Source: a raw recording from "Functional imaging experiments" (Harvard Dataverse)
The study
Two-photon imaging of one mushroom body output neuron type per fly (MBON03, MBON04 or MBON22) in 27 tethered Drosophila, each recorded in five 5-min trials: alone, before, during, and 1 h and 2 h after a second fly entered the arena. The alone trial is each fly's control.

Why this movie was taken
It is epoch 4 of 5 for one adult female, single-housed (inferred from the label "iso"), head-fixed on an air-supported ball, 1 h after a second fly entered, still together. MBON04 (beta'2mp-bilateral) neurites express GCaMP6s and tdTomato. One field, three panels: top, green, GCaMP6s (calcium); middle, GCaMP6s dF/F, black (0 or less) through purple and orange to pale yellow (1.5 or more), F0 being each pixel's 20th percentile; bottom, magenta, tdTomato, calcium-insensitive structural marker. Single plane, 0.311 µm/pixel, orientation unknown; 300 frames 1.00 s apart, each the mean of 8 raw frames. No timed stimulus; walking and encounters are not shown. Frames are aligned on tdTomato and smoothed; exposed edges are filled by reflection. Focal drift, deformation and bleaching are uncorrected, so changes shared with tdTomato may not be calcium. The authors excluded the first minute, as laser onset appeared to affect fluorescence. Not chosen for its content; may be uneventful.

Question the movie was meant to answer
Does calcium in MBON04 neurites change during this trial and, if so, when and where, independently of tdTomato?

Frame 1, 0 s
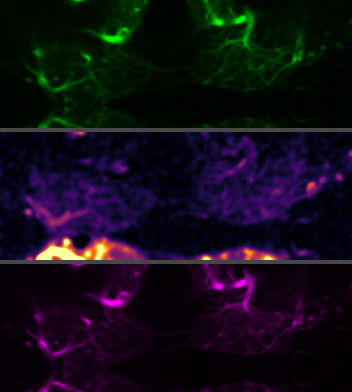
MBON04 is a mushroom body output neuron type, and it shows here as a pair of arbors, one per hemisphere, with thick trunks splitting into fine branches and a thin neurite that appears to cross the midline. From other work, this type is glutamatergic, with one cell per hemisphere; each cell has only sparse dendrites in the β'2mp zone but sends dense axons to both hemispheres (PMC4273437). Kenyon cells should drive the dendrites, dopamine can adjust those synapses, and activating groups of glutamatergic output neurons that include this type makes flies avoid a place (PMC4273436). The fine branches here could therefore be axonal, dendritic or both; the movie does not say. The experiment asks whether activity differs after an hour of company. Spikes and synaptic input should raise calcium and brighten GCaMP6s over about a second, leaving tdTomato unchanged.

At the start, both arbors sit modestly above their own low baseline, with slightly higher values along one lateral V-shaped neurite and in bead-like swellings, possibly boutons, beside the opposite arbor. The bright trunks mostly reflect neurite thickness and expression, as tdTomato is bright there too. The diffuse elevation could be tonic activity, but laser onset, early focus or bleaching could also produce it. The intense dF/F at the lower edge cannot be read as firing: it is mirrored fill, repeated in tdTomato. No discrete calcium event can be claimed from one frame.

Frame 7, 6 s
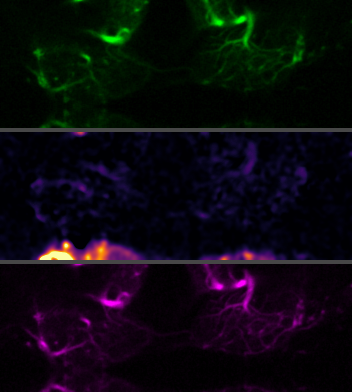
Calcium in MBON04 probably falls over these six seconds, in both arbors together. The diffuse GCaMP6s elevation drops mostly within the first three seconds, then levels off near baseline, leaving only weak, shifting patches along the trunks and branches. The lateral V-shaped neurite is the clearest case: its signal is briefly concentrated near the bend at 1 s, then fades, while tdTomato still outlines the same neurite strongly, so a loss of focus alone explains this poorly. The bead-like swellings beside the opposite arbor fade too, but they also weaken in tdTomato, so drift may contribute there.

A fall over a few seconds would fit calcium being pumped out and GCaMP6s slowly releasing it after earlier activity. Shared input could make both sides decline together, but so could a response to laser onset or light-driven dimming specific to GCaMP6s. Because this lies in the minute the authors excluded, it cannot be tied to the companion fly.

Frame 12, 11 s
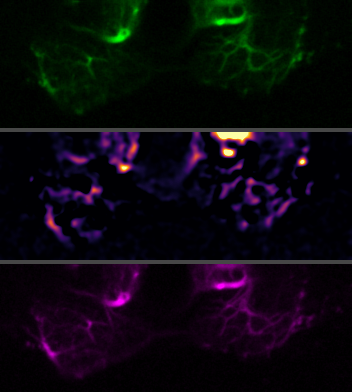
MBON04 gives no sign of a calcium event here; instead, the brain probably moves, carrying different parts of both arbors through the imaging plane. From 6 to 8 s the plane holds steady and GCaMP6s stays near baseline, apart from a faint rise along branches at 7 s that is gone a second later, so the earlier decline has settled.

At 9 s the sampled anatomy changes abruptly, partly reverts at 10 s, then shifts further at 11 s. One limb of the lateral V-shaped neurite and the midline-crossing neurite fade, while other branches of the opposite arbor sharpen and its thick trunk dims. tdTomato repeats these changes. The patchy high dF/F, with black gaps beside it, therefore mostly marks branches entering pixels that were previously dim; the saturated upper edge also includes mirrored trunk at 10 s.

Muscle contraction during walking or proboscis movement could displace the brain this quickly, but behaviour is not shown. A small calcium change could be hidden beneath this motion.

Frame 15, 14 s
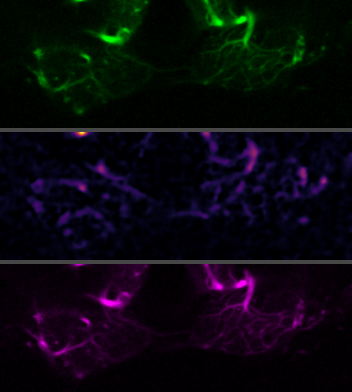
MBON04 returns close to its earlier position within about a second, supporting a transient, largely reversible brain displacement rather than firing at 9 to 11 s. By 12 s the long limb of the lateral V-shaped neurite, the midline-crossing neurite and the opposite arbor's thick trunk are back in both reporters, and the strong dF/F patches collapse. GCaMP6s usually takes a second or more to dim after a large calcium rise, so the weak signal at 12 and 13 s argues against a large, widespread transient at 11 s.

A weak shared calcium rise probably follows the return. At 13 and 14 s GCaMP6s in the V is about 10% brighter than at 8 s, just before the displacement, although tdTomato there is within about 3% of its earlier level; the fine branches of both arbors rise by only a few per cent. The stronger dF/F along the opposite trunk and the midline neurites at 14 s is different: tdTomato sharpens there too, so a slight shift in depth explains that part. Renewed drive or a state change could cause the small rise, but it lies in the excluded first minute.

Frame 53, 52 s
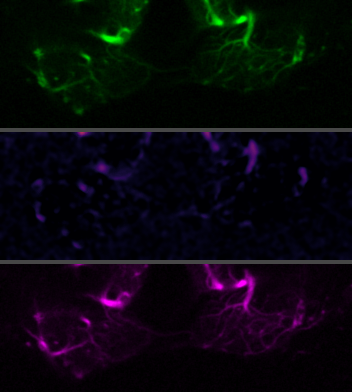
MBON04 shows no large or sustained calcium event over these 38 s, but it is not flat: shallow rises shared by both arbors peak near 22, 40 and 48 s, with lows near 18, 28, 36 and 51 s. In the lateral V-shaped neurite GCaMP6s moves by roughly 10% either side of its mean, while tdTomato there stays within a few per cent outside displacements; the fine branches move less and in step. This looks like weak, fluctuating drive reaching both sides together.

The brighter dF/F is mostly brain movement. At 29 and 38 s the brain is briefly displaced, with altered trunks and forked branches in both reporters, and it is back a second later. The spots along one side of the opposite trunk, at the near trunk tip and at the bead-like swellings, at 14, 27 and 52 s, alternate with a different set at 20 and 33 s, as a brain shifting between two nearby positions would produce.

This is still the excluded first minute, so laser onset may shape the slow changes.

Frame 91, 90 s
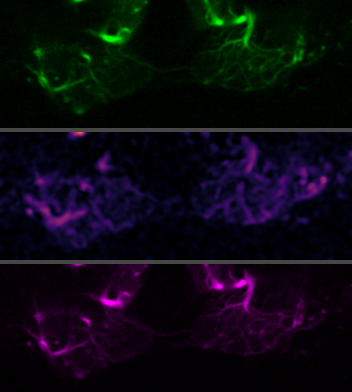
MBON04's calcium rises and falls three times after the excluded first minute, each time in both arbors together. In the lateral V-shaped neurite GCaMP6s climbs by about 40% between 64 and 67 s, returns to its low by 75 s, climbs again to a broad peak at 80 to 83 s, drops by 85 s, and climbs about 40% to a third peak at 90 s. The fine branches on both sides and the bead-like swellings brighten with it, by smaller amounts. tdTomato in the V changes by no more than about 7% over each rise, so a change of depth explains them poorly.

Brain movement is mixed in. The patchy dF/F with black gaps at 65 s, and the recurring elevation beside the opposite trunk, follow tdTomato and are positional; a mild displacement also runs from 86 to 88 s, just before the third peak.

Because each MBON04 cell is known to send axons to both hemispheres, one active cell could raise both sides, as could input shared by the pair. Drive to the cells or a change in the fly's state are possible causes, but neither is shown.

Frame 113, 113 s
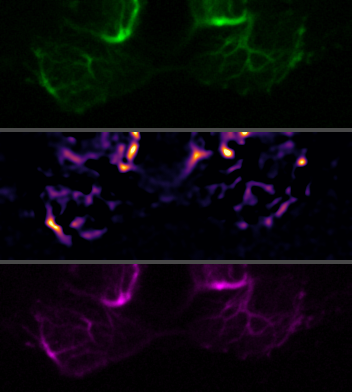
MBON04's calcium rise at 90 s was brief, and another follows at 103 s. By 94 s the lateral V-shaped neurite and the fine branches of both arbors are back near baseline, while tdTomato still shows the same branches, so calcium was probably cleared within about four seconds of the peak.

The intense dF/F at 102 s is brain displacement: one limb of the V fades, the opposite arbor's descending trunk dims and forked branches appear, in both reporters. The brain is back by 103 s, yet MBON04 is not at baseline. GCaMP6s is raised by about 20% in the V and 13% in the fine branches of both arbors compared with 101 s, with tdTomato almost unchanged. This shared rise fades by 106 to 107 s. The spots along the opposite trunk and near trunk tip at 95 and 109 s are the usual positional set.

At 113 s the brain is displaced further, bringing a long ascending limb of the near trunk into view; calcium cannot be judged there. Returning to a similar displaced position could reflect a repeated muscle contraction, and movement may be linked to the rise at 103 s, but behaviour is not shown.

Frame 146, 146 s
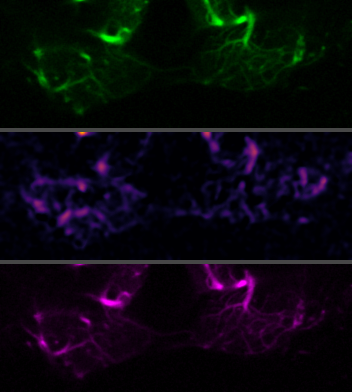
MBON04 has three calcium rises here, each just after the brain returns from a displacement. By 114 s the usual branches are back in both reporters, but GCaMP6s stays diffusely raised in both arbors and climbs in the lateral V until 117 s, about 35% above its level at 111 s while tdTomato rises only about 4%; it is gone by 120 s. At 127 to 129 s a milder displacement alters the trunks and V in both reporters. A smaller rise follows, clearest in the V at 131 to 133 s, and both arbors are quiet by 135 s.

The spots at 141 s, along the opposite trunk, near trunk tip and swellings, match the recurring positional set, and a slight displacement follows at 143 s. Then, between 144 and 146 s, GCaMP6s climbs by about a quarter in the V, by 17% in the fine branches around it and by about 11% in the opposite arbor, with tdTomato changing by no more than about 5%. This rise is therefore shared but stronger on the V's side. Uneven drive to the two cells could favour one side, but a local difference in depth could exaggerate it.

Movement-related input or a state change could couple displacement to calcium; behaviour is not shown.

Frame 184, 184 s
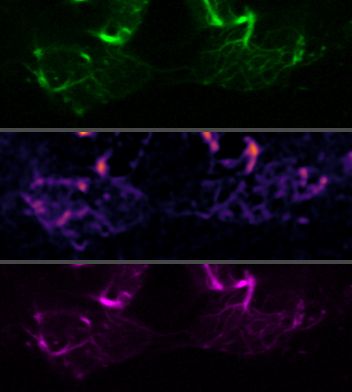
MBON04 keeps rising and falling in both arbors together, with calcium highest at 184 s. The rise at 146 s is gone by 152 s. A broad, low one lasts from about 156 to 162 s, filling the fine branches on both sides, then GCaMP6s sinks to its lowest level of this interval at 168 s.

At 169 s the brain is briefly displaced. One second later it is back, and GCaMP6s has jumped: about 45% in the lateral V and 17 to 22% in the fine branches of both arbors compared with 168 s, against about 5% in tdTomato. The elevation holds until about 174 s and fades by 176 s. A second displacement, at 178 s, produces the intense dF/F then, with altered trunks and forked branches in both reporters; only a weak elevation follows.

Between 182 and 184 s the V and fine branches rise again while tdTomato changes by only a few per cent. The recurring spots on the opposite trunk and near trunk tip are strong, so position adds to the picture there. No displacement comes just before this rise or the one at 156 s, so movement of the brain is not required for calcium to rise. What drives these rises is not shown.

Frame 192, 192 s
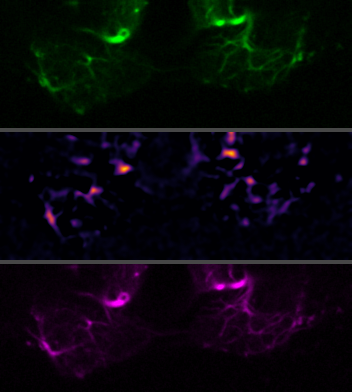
MBON04's shared calcium rise at 184 s fades over about three seconds. From 184 to 187 s the GCaMP6s elevation thins along the fine branches of both arbors and the lateral V, where it falls by about a fifth, while tdTomato there stays nearly unchanged. The plane does not hold quite still: the positional spots on the opposite trunk and near trunk tip are even stronger at 187 s. A shift that strengthens them would not by itself dim the V at constant tdTomato, so calcium clearance is the better explanation. At 188 s those spots collapse too, as the plane shifts back and both arbors sit near baseline.

By 189 s the brain is displaced again: in both reporters the opposite arbor's ascending trunk limb drops out, forked branches appear below it and the near trunk shows a loop. The displacement eases partly at 190 s, then deepens again through 192 s, suggesting a repeated or unsteady posture rather than a single twitch. Within it, GCaMP6s in the V weakens from 190 to 192 s more than tdTomato does. That could be a small calcium fall, but residual settling in depth is equally plausible.

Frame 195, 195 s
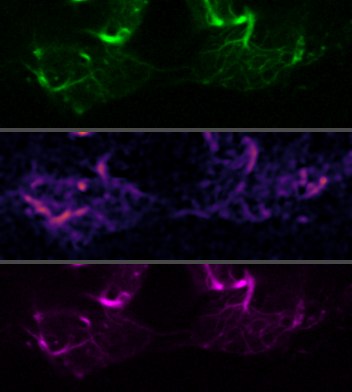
MBON04 undergoes a strong shared calcium rise here, starting around the time the brain returns from its displaced position. At 193 s, with anatomy still displaced, GCaMP6s strengthens slightly along the curved outer branch and V. By 194 s the opposite trunk's usual limb and fine branches are back in both reporters, yet both arbors carry a diffuse elevation that fills their fine branches and persists at 195 s.

The lateral V is the strongest evidence. Part of its brightening since 192 s is simply the neurite returning to the plane, since its tdTomato recovers by about 10%. The fairer comparison is 188 s, when the brain was last in its usual position: tdTomato in the V is the same at 195 s, but GCaMP6s is about 36% higher there, and 11 to 18% higher in the fine branches of the two arbors. The stronger signals along the opposite trunk and at the swellings are probably still partly positional.

Input or a state change accompanying a movement could drive both sides, and each cell's axons reach both hemispheres, but the cause is a guess, as behaviour is not shown. How long the rise lasts is not yet known.

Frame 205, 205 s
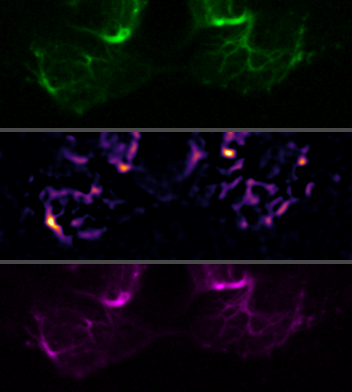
MBON04's calcium does not return to baseline after 195 s; it drops part of the way and then stays raised. By 197 s the lateral V has lost roughly half of its rise, and the diffuse elevation thins in both arbors. A small depth change contributes to that appearance, because different spots light up on both trunks at 197 and 198 s. From 198 to 204 s, though, GCaMP6s in the V remains about 17 to 22% above its level at 188 s, before the rise, with tdTomato no higher than then. The fine branches of both arbors stay mildly raised too, most clearly at 199 to 202 s.

A fast peak followed by a lower plateau of at least seven seconds fits input that weakens but continues, since calcium from a single burst should have been cleared and released by GCaMP6s within a few seconds, as happened after 184 s.

At 205 s the brain is displaced again: in both reporters the V's long limb and the opposite trunk's descending limb dim and forked branches appear. The intense, gap-flanked dF/F therefore marks relocated neurites, and calcium cannot be judged in this frame.

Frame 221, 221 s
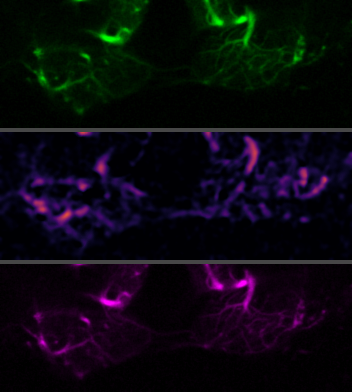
MBON04 stays raised until about 210 s, falls, and then has one of its strongest calcium rises. By 206 s the brain has returned from its displacement, and GCaMP6s is still diffusely raised in both arbors, reaching about 25% above its later trough in the lateral V at 208 s. It then thins, and by 211 to 214 s the V is back near its level before the rise at 195 s. The elevation that began then has thus lasted some 15 s, with a second hump.

At 215 s the brain is briefly displaced: both trunks and the V change in both reporters. By 216 s it is back, and GCaMP6s climbs steadily in the V to a peak at 218 to 219 s, about 40% above 214 s, while tdTomato rises only about 3%. The fine branches of both arbors brighten by roughly 10%. At 221 s the trunk spots, swellings and lower midline neurite resemble those at 213 s, so the plane is similar, yet the V is clearly stronger.

Again a rise follows a return from displacement. Movement-related input or a state change could link them, and settling in depth could add a little, but behaviour is not shown.

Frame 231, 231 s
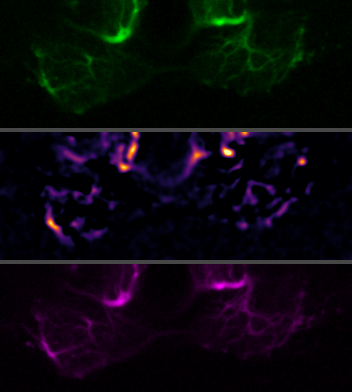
MBON04's calcium rise from 216 s ends here, over several seconds and before the brain next moves. At 223 s the signal is concentrated at the bend of the lateral V while the trunk spots change, so a brief depth shift contributes. The fairer comparison is 224 s, when the usual trunk spots return at least as strongly as at 221 s: the V is weaker, but a diffuse elevation still fills the fine branches around it. This thins by 226 to 228 s and reaches near baseline by 229 s, with little change in tdTomato. That fits falling input and calcium clearance after a rise lasting about 12 s in all.

By 230 s the brain is moving and at 231 s it is clearly displaced: both reporters lose the V's long limb and gain the near trunk's ascending limb, as at 113 s. The intense dF/F is therefore mostly relocated neurite. MBON04 had already quietened, as it had before the displacements at 113, 169 and 215 s. Displacement therefore did not accompany this rise; if the two are linked, movement comes at a calcium low, with rises tending to follow the return.

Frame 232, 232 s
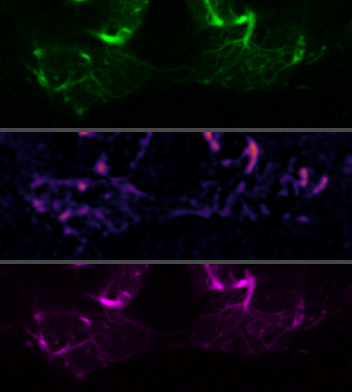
MBON04 returns to its usual position within a second, so this displacement was short, under about three seconds. The lateral V's long limb, the opposite trunk's descending limb and the midline neurites are back in both reporters, while the near trunk's ascending limb has largely gone. The intense dF/F collapses just as fast, including the faint band bridging the two trunks. GCaMP6s would usually dim more slowly after a large calcium rise, which supports relocated neurites as the main source at 231 s. A brief muscle contraction could move the brain this way, but that is a guess.

What remains is weak but probably includes calcium. The spots on both trunks and at the swellings match the recurring positional set. Compared with 229 s, the last frame before the displacement, GCaMP6s in the V is about 7% brighter although its tdTomato is about 4% dimmer, and the fine branches around it have risen slightly more than their tdTomato. The opposite arbor barely changes. This is the same order as at 195 and 216 s, a return followed by raised calcium, but much smaller, and one frame cannot show whether it will grow.

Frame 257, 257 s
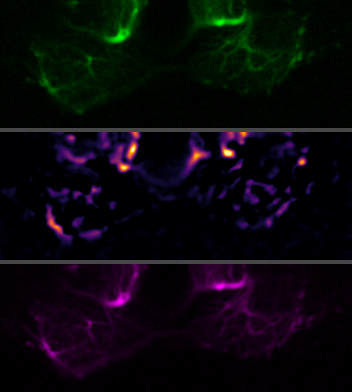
MBON04 has two more calcium rises here, each following a brain displacement and each lasting a few seconds. At 236 to 237 s both reporters show the displaced arrangement. By 238 s the usual anatomy is back, and GCaMP6s in the lateral V is about 18% higher than at 235 s at the same tdTomato level, with smaller elevations in both arbors. It decays steadily, and by 245 s the V and fine branches are at a low, though tdTomato still shows nearly the same anatomy as at 240 s. The brighter trunk spots at 240 s are positional.

A second displacement comes at 249 s. By 251 s GCaMP6s is diffusely raised through both arbors: about a third higher in the V than at 248 s, and 12 to 15% higher in the fine branches, while tdTomato has risen by no more than about 5%. The faint signal at 253 s is the tail of this rise, which has gone by 255 s.

By 257 s the brain is displaced again: both reporters lose the V's long limb and the opposite trunk's descending limb and gain the near trunk's ascending limb. Each displacement since 231 s has begun with calcium low or falling. Recurring postures or muscle contractions could do this, but behaviour is not shown.

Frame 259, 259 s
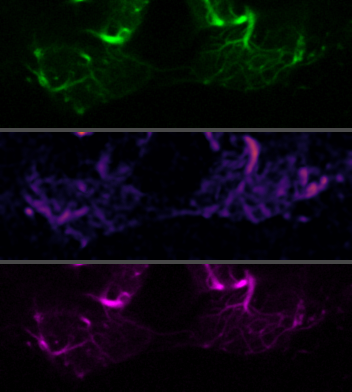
MBON04 probably begins another small calcium rise shared by both arbors at 259 s, just after the brain returns from its displaced position. By 258 s the lateral V's long limb and the opposite trunk's descending limb are back in both reporters, and the intense dF/F has collapsed to a faint elevation, mainly in the opposite arbor. That rapid loss argues against a large calcium signal at 257 s.

Between 258 and 259 s, GCaMP6s strengthens along the V, through the fine branches on both sides and in the lower midline neurite, while tdTomato in the V and most branches changes little. The stronger signals on the opposite descending limb and at the swellings match the recurring positional set, so a slight depth shift contributes.

The same order, return then diffuse elevation, appeared at 195, 208 and 232 s. Movement-related input could cause it, but so could the brain settling in depth. How long it lasts is not yet known.

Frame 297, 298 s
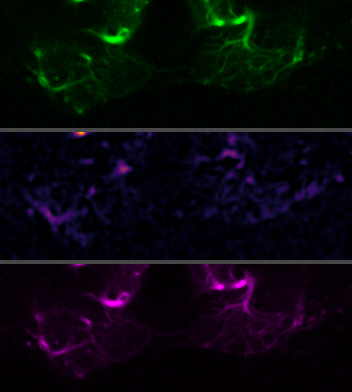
MBON04's calcium rise at 259 s was short, and three clear ones follow it. By 262 to 265 s the lateral V has dimmed and the diffuse elevation has thinned in both arbors. Without any marked displacement, GCaMP6s then rises again from 266 s and stays up until about 272 s, in the V and the fine branches of both arbors, before falling by about a quarter in the V by 275 s with tdTomato nearly constant. The V signal at 272 s is the tail of this rise, not just position.

At 278 s the brain is displaced, the opposite trunk's two bright segments joining in both reporters, and it is easing back at 279 s. The V is then raised by about a quarter over 277 s until 282 s, and is quiet again by 285 to 286 s. At 292 to 293 s a second displacement, as strong as that at 278 s, brings the familiar spots and forked branches. By 295 to 296 s the usual anatomy is back and both arbors fill with GCaMP6s, the V up about 25% over 291 s while tdTomato is up about 6%. By 298 s this is fading.

MBON04 thus keeps rising and falling in both arbors, with nothing sustained for longer than about 15 to 20 s. This trial alone cannot tie that to company.

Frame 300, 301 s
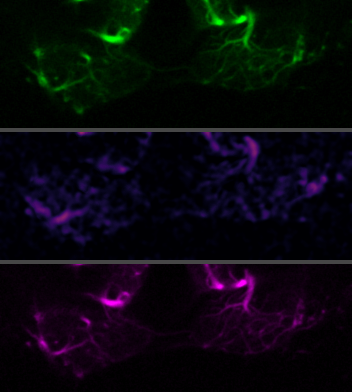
MBON04 ends the trial with its calcium still modestly raised, on top of a brief shift in brain position. Between 298 and 299 s, GCaMP6s jumps along the opposite trunk's limbs, the fine branches of both arbors and the lower midline neurite. tdTomato also sharpens along the opposite trunk's inner limb, and the pattern resembles the recurring positional set, so depth explains much of that jump. It holds at 300 s, and by 301 s the trunk spots and midline neurite weaken.

The lateral V behaves differently. Its GCaMP6s had been falling after the rise at 296 s, but from 298 s it climbs by about 7% and stays there to the last frame, while tdTomato in it changes by only about 1%. The fine branches of both arbors also remain above what their tdTomato would predict, at about the same level throughout. This fits calcium that has not fully fallen since 296 s and is probably topped up by further weak drive to the cells, rather than a new large event. The recording stops before any decay can be followed.

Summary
MBON04 has an arbor in each hemisphere, joined by thin midline neurites. From other work, each cell has sparse dendrites in the β'2mp zone and dense axons to both hemispheres (PMC4273437), and activating groups that include it makes flies avoid a place (PMC4273436). Input and spiking should brighten GCaMP6s but not tdTomato.

An elevation at 0 s fell within about three seconds; a similar fall starts this fly's other four trials, so laser onset probably contributes. After the excluded minute, calcium rose and fell throughout, about 18 times at intervals of very roughly 13 s, in both arbors together. Peaks came near 68, 81, 90, 103, 117, 131, 146, 158, 170, 184, 195, 219, 238, 251, 259, 267, 280 and 295 s. Most lasted 4 to 12 s; the one from 194 s lasted about 15 s.

The strongest dF/F was brain displacement, at 9–11, 29, 38, 102, 113, 127–129, 169, 178, 189–193, 205, 215, 230–231, 236–237, 249, 256–257, 278–279 and 292–293 s, when both reporters showed altered trunks and branches.

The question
Yes, calcium changes independently of tdTomato. GCaMP6s in the lateral V-shaped neurite varied from about 0.88 to 1.25 of its median while tdTomato stayed within about 7%; the fine branches varied by about 10% either way. The GCaMP6s/tdTomato ratio moved together in the V and both arbors (correlations about 0.8 to 0.95 with slow trends removed), brain position did not predict it, and it barely moved in the near trunk. The best cases are 90, 195 and 219 s. Sizes are lower bounds, being averages over mixed neurites in one plane.

The fluctuations cannot be attributed to company. In the same fly's alone trial the V fluctuated as much and as often (20 peaks by the same criterion). The V's GCaMP6s also crept up about 16% from 20–60 s to the last two minutes, but laser recovery or slow drift could do that.

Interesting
First, calcium in the V was higher after every brain displacement following the first minute than before it, typically from a low. The first 13 averaged about 16%, against about 5% after similar lows without displacement. Movement or a state change might drive the cells. Confidence is moderate that this happened here and low that it is general: five brief displacements in the alone trial showed no such effect, and several rises had no displacement. Film legs and proboscis during volumetric imaging, with a calcium-insensitive green control.

Second, both sides rise together. One cell's axons could do this alone, as could input shared by the pair. Label and silence a single MBON04, then image both arbors.

Third, the V shows the largest changes and the trunk almost none. Thin, strongly driven or synapse-rich processes could explain this, but the V's identity is unknown. Map dendritic and presynaptic markers onto it.

